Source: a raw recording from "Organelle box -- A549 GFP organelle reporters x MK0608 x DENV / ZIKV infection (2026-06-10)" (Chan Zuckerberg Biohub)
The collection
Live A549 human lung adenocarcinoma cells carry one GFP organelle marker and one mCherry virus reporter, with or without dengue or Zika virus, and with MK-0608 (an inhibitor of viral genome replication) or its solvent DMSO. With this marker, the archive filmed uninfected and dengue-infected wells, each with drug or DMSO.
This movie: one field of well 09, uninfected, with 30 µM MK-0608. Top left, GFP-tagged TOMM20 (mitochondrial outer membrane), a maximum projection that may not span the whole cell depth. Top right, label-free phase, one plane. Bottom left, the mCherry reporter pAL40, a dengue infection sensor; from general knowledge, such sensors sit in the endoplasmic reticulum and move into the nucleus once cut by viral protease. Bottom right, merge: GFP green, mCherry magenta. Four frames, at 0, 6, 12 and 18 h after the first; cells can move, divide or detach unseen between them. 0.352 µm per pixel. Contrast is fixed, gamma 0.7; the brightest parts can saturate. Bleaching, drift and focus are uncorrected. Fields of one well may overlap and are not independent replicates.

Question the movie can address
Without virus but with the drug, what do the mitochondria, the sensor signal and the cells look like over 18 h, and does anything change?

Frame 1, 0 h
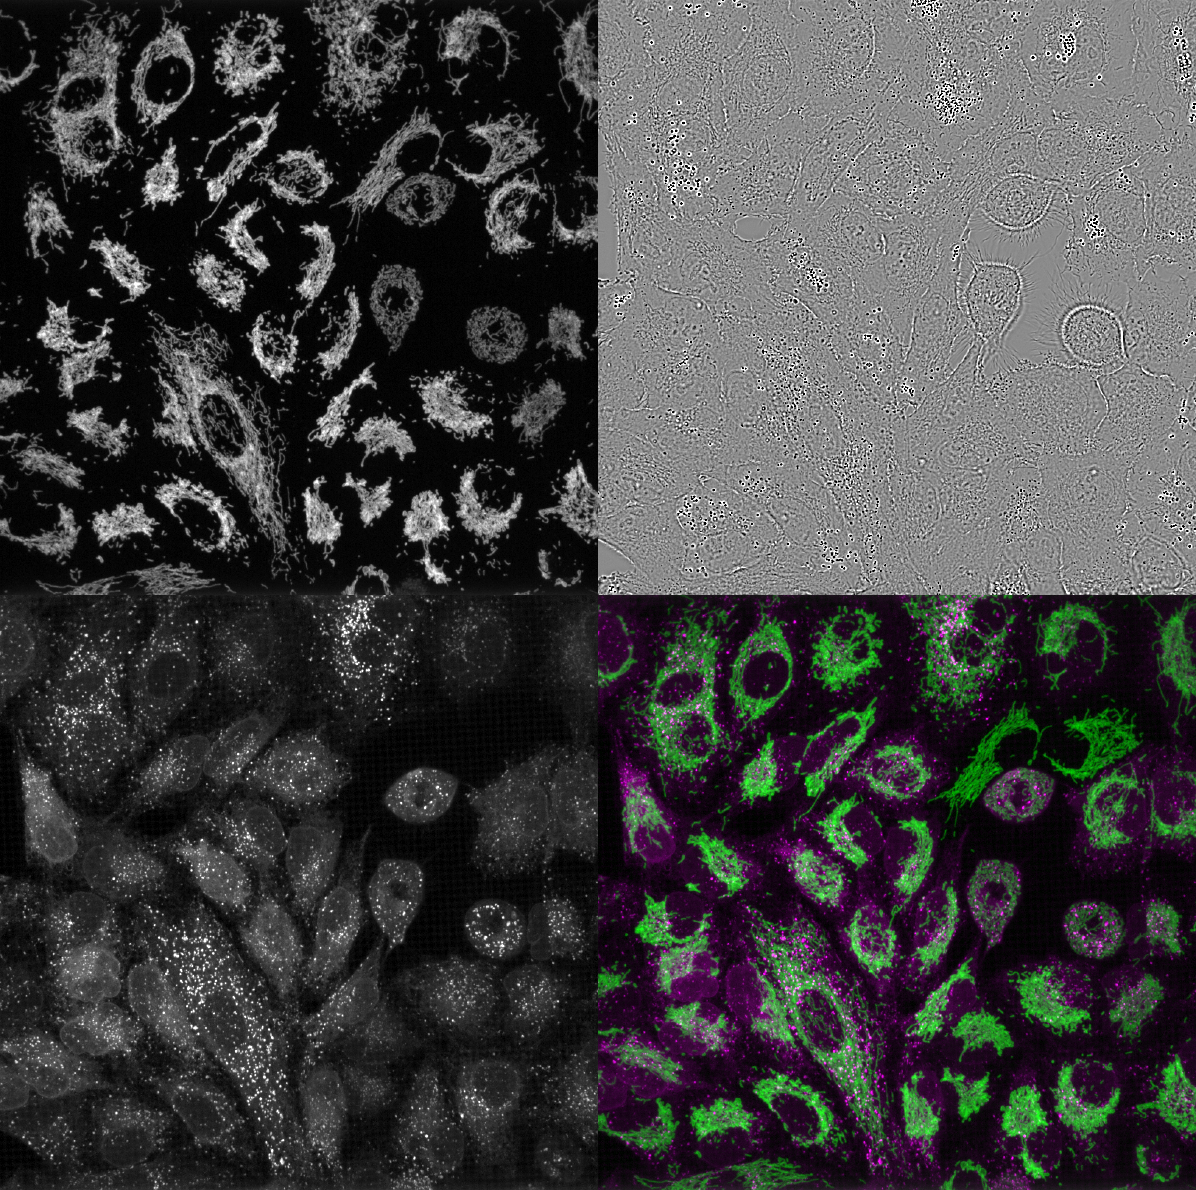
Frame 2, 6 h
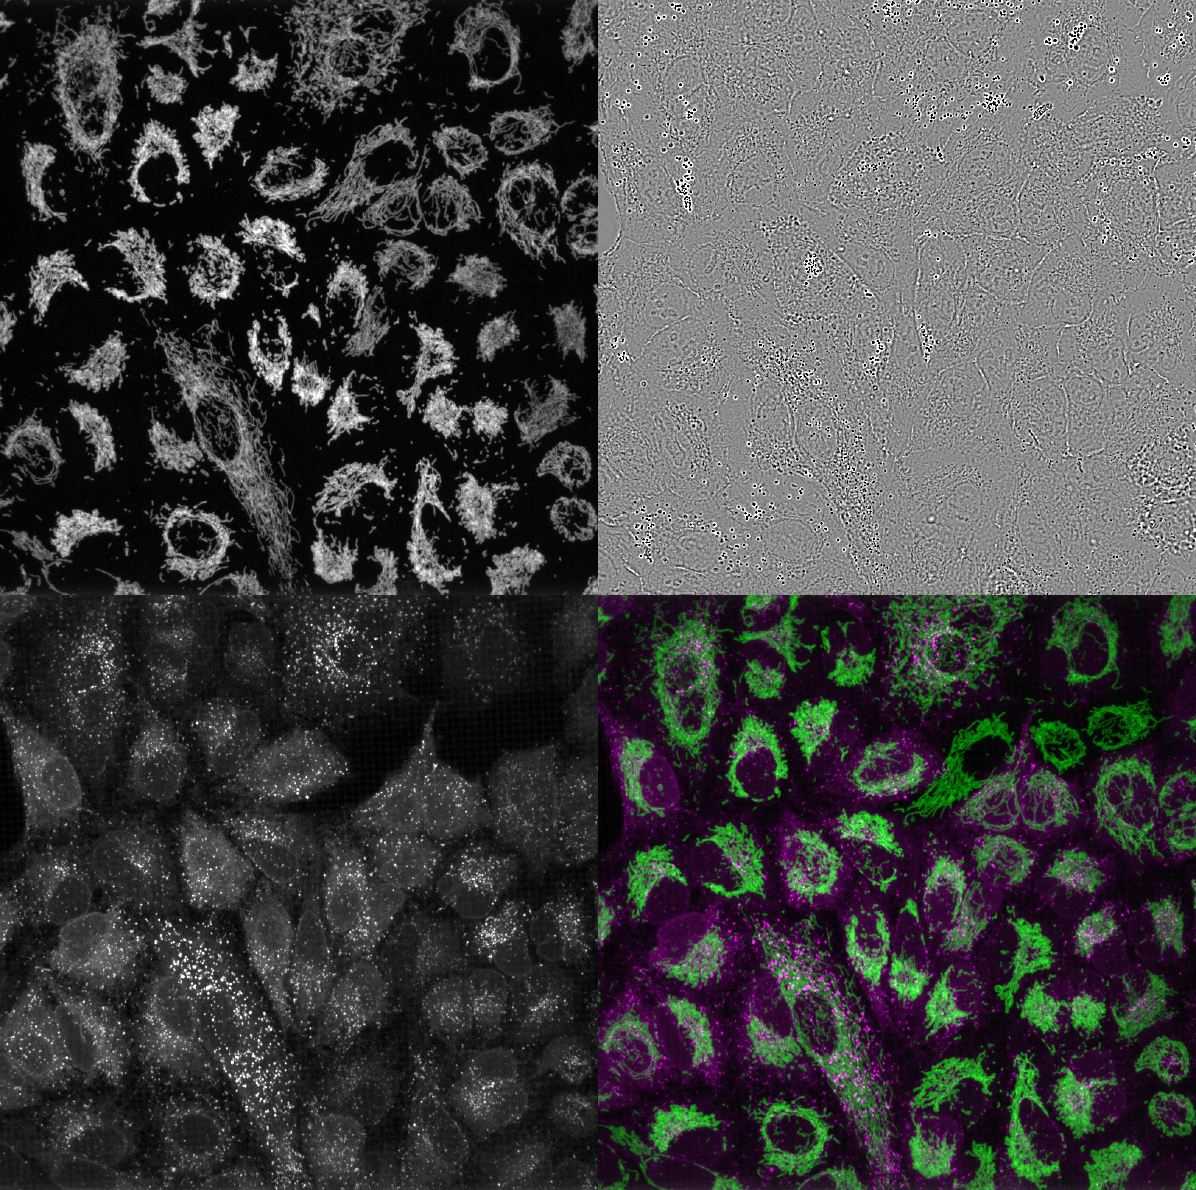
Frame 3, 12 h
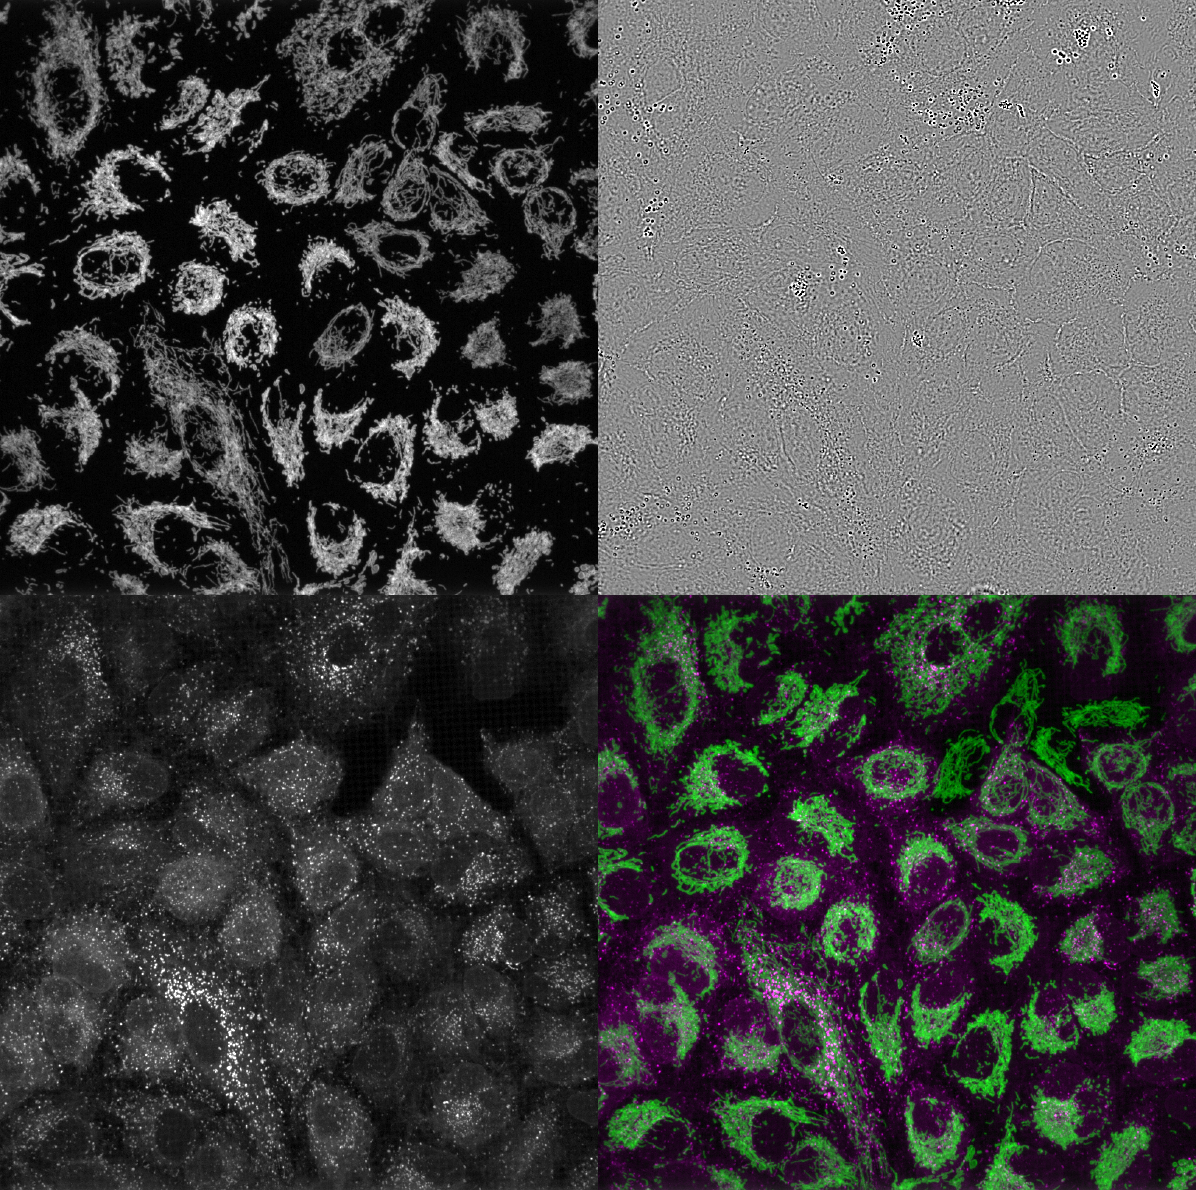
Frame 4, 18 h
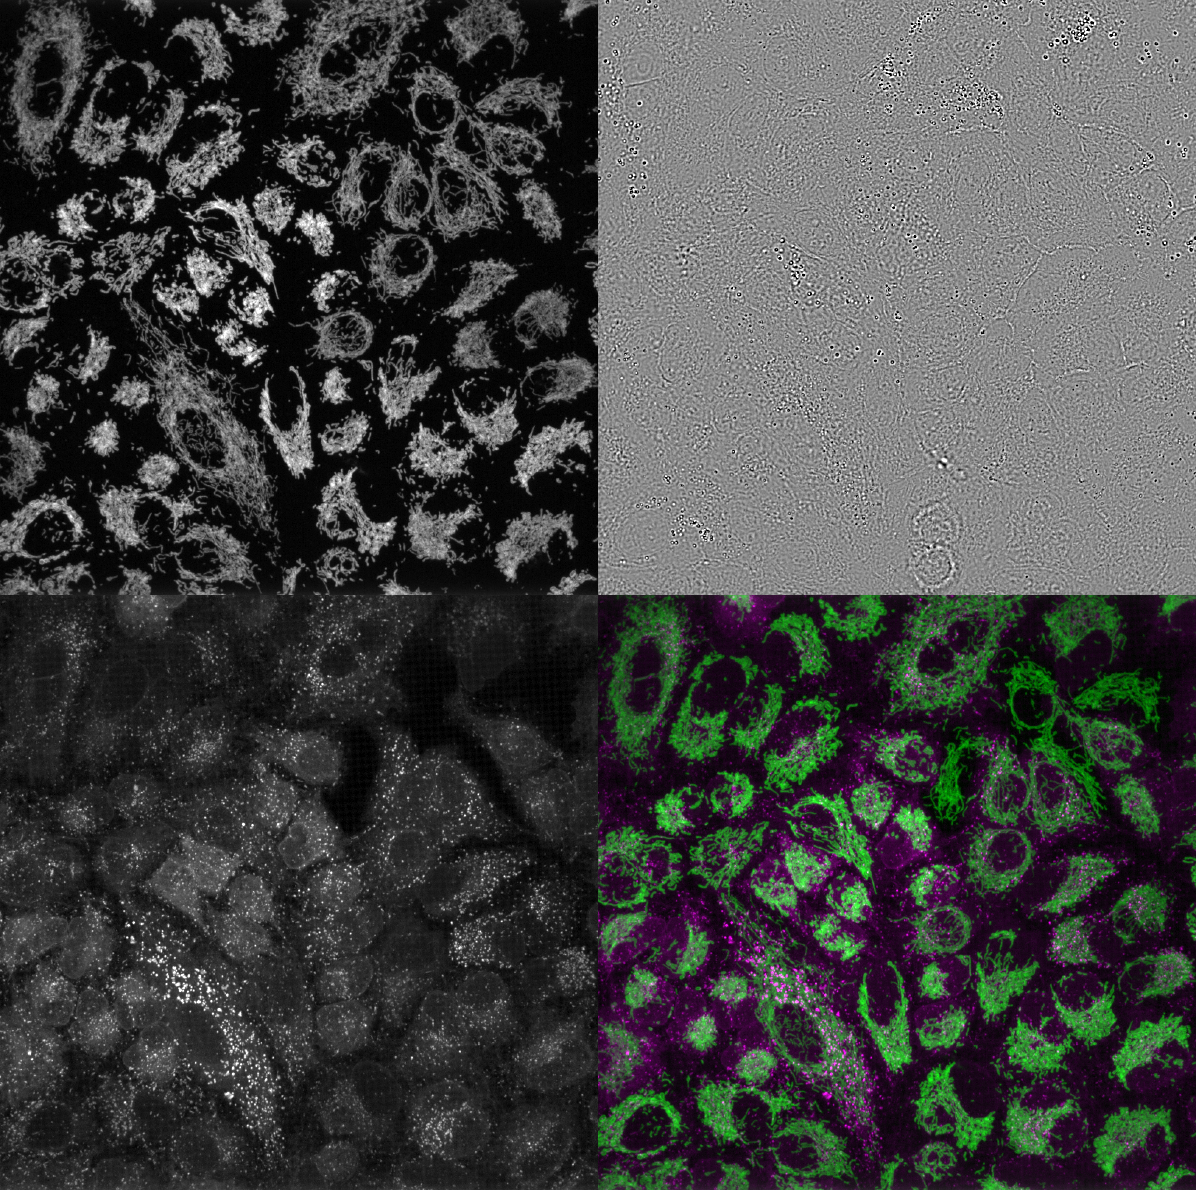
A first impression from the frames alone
All three probable mitotic cells may leave daughter pairs that stay low in TOMM20 for 18 h. The frames show three compact cells with TOMM20 clearly dimmer than most neighbours. At 6 h their area holds the dim touching pair and two small, dim, dense cells. It also holds two dim cells with fine filaments near where the teardrop-shaped compact cell stood, which could be the third cell's daughters; the notes left its fate unclear. Dim cells in similar relative positions recur at 12 and 18 h, including two dim filamentous rings and two small dim cells. Mitotic rounding alone would not explain dimness that outlasts spreading. I infer an inherited low expression level of the TOMM20 reporter, or a related family of cells, which would also help explain their near-synchronous division. Lineage is inferred across 6 h gaps.

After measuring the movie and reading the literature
Dividing cells look dim, then partly recover
Three of three rounded, probably dividing cells show very dim mitochondria, but six hours later their six likely daughters are only 1-18% below the field's typical level and look like unrelated cells beside them, so most of the dimness goes with being round; a small inherited part remains possible.

Two decisive tests cannot be run: dense tracking for lineage and a full-depth z-stack for marker content. Everything below rests on four frames and a maximum projection, which could itself have produced the dimness.

Three rounded cells beside the gap at 0 h look mitotic: phase shows halos and retraction fibres, and the sensor avoids a central zone. By 6 h they are gone, and three candidate daughter pairs occupy the space. Sensor texture supports this for the round cell, which shares large bright puncta with two small dense cells.

The initial dimness is real: 3 of 3 are at 0.52-0.62 of the field median. The six probable daughters are at 0.82-0.99 at 6 h, 0.84-0.92 at 12 h and 0.78-0.90 at 18 h. Each daughter has about the projected signal of its whole mother, so 3 of 3 pairs total 2.0-2.3 times the mother, at every threshold tried; two non-dividing neighbours changed 0.91 and 1.21 times. I infer that a tall round cell with dispersed mitochondria is underestimated in this projection, as published cautions suggest (PMC13398926). Rapid resynthesis is less likely but not excluded.

Other movies mostly agree. Nine of twelve rounded cells are at or below 0.72, eight of them in DMSO fields, so the drug is not needed. In field_0_8_000000 the cells later at those places are at 0.97-1.41. Against this, three rounded cells in field_0_9_001000 are near the median, a probable telophase pair in field_0_9_002001 is bright, and mCherry is not reduced in the main movie's rounded cells.

The residual deficit is weakly specific. All six positions stay below the median, but so do many neighbours, including mCherry-null cells apparently of another family. Daughters do not differ from near non-lineage cells (p=0.13-0.59) and differ from far ones only at 12 and 18 h (p about 0.035, uncorrected). Dim cells cluster more than independent cells would (85 of 1417 groups of six in other movies against 1.6% expected), and in field_0_8_002002 a dim filamentous cell precedes a dim round pair and is followed by dim cells. That supports some inheritance of reporter level, or local conditions.

So the first reader was right that the cells are dim, probably divide, and leave daughters slightly below the median, but not that marked dimness outlasts spreading. Inheritance of reporter level is already established (PMC4274012; PMC6418128). Kinship and synchrony rest on adjacency alone. The result is ordinary, and warns against reading projected TOMM20 brightness in rounded cells as content.

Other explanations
Heritable low reporter level: as a contributor 0.5, as main cause of the 0 h dimness 0.15. For: 6 of 6 below median at three times; dim cells cluster beyond independence; in field_0_8_002002 dimness apparently precedes and follows a division. Against: large rebound, no separation from near non-lineage cells, equal dimness of mCherry-null cells, normal followers in field_0_8_000000.
All three cells one synchronous family: adjacency only; mCherry texture of the round cell differs from the other two. 0.15.
True loss and resynthesis of TOMM20-GFP within 6 h: 0.07, not excluded by a projection.
Mistaken identity for some of the six: 0.2.
Shading: right edge 0.86-1.01 v up to 1.12 in centre over five movies; partial contributor to the residual, not to the rebound.
Drug: dim rounded cells occur in DMSO wells. 0.03.
Bleaching or display: field median 0.295, 0.272, 0.260, 0.275. 0.03.

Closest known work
PMC4274012 (opened, passages; nearest): stable fluorescent reporters keep mother-like levels across divisions, low cells giving low lineages, by time lapse. Same idea; here a mitochondrial marker and 6 h gaps. Nothing firmly new is left.
PMC6418128 (opened, passages): sister and mother-daughter correlation of transcriptional reporters in mouse ES cells; cites Sigal 2006, protein memory in lung carcinoma cells (not opened).
PMC13398926 (opened, passages): mitotic cells are compact and three-dimensional, with mitochondrial intensity varying along Z; warns of projection artefacts, uses TOMM20. Measures shape, not brightness recovery.
PMC3001896 (opened, passages): mitochondrial mass varies and is split unevenly at division; here probable sisters are similar (within about 20%).
PMC4228054 (opened, passages): Myo19 supports symmetric partitioning in HeLa.

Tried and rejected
Automatic segmentation split two mothers and merged the touching pair, so mothers and 6 h daughters were measured with hand-placed ellipses; 12 and 18 h values rest on segmentation with some split cells. Area did not explain brightness consistently (rho -0.11, 0.13, 0.12, -0.23). Threshold choice does not change the mother-daughter result. Pair sums were not attempted in other movies because daughters there cannot be identified well. No infected movie was opened.

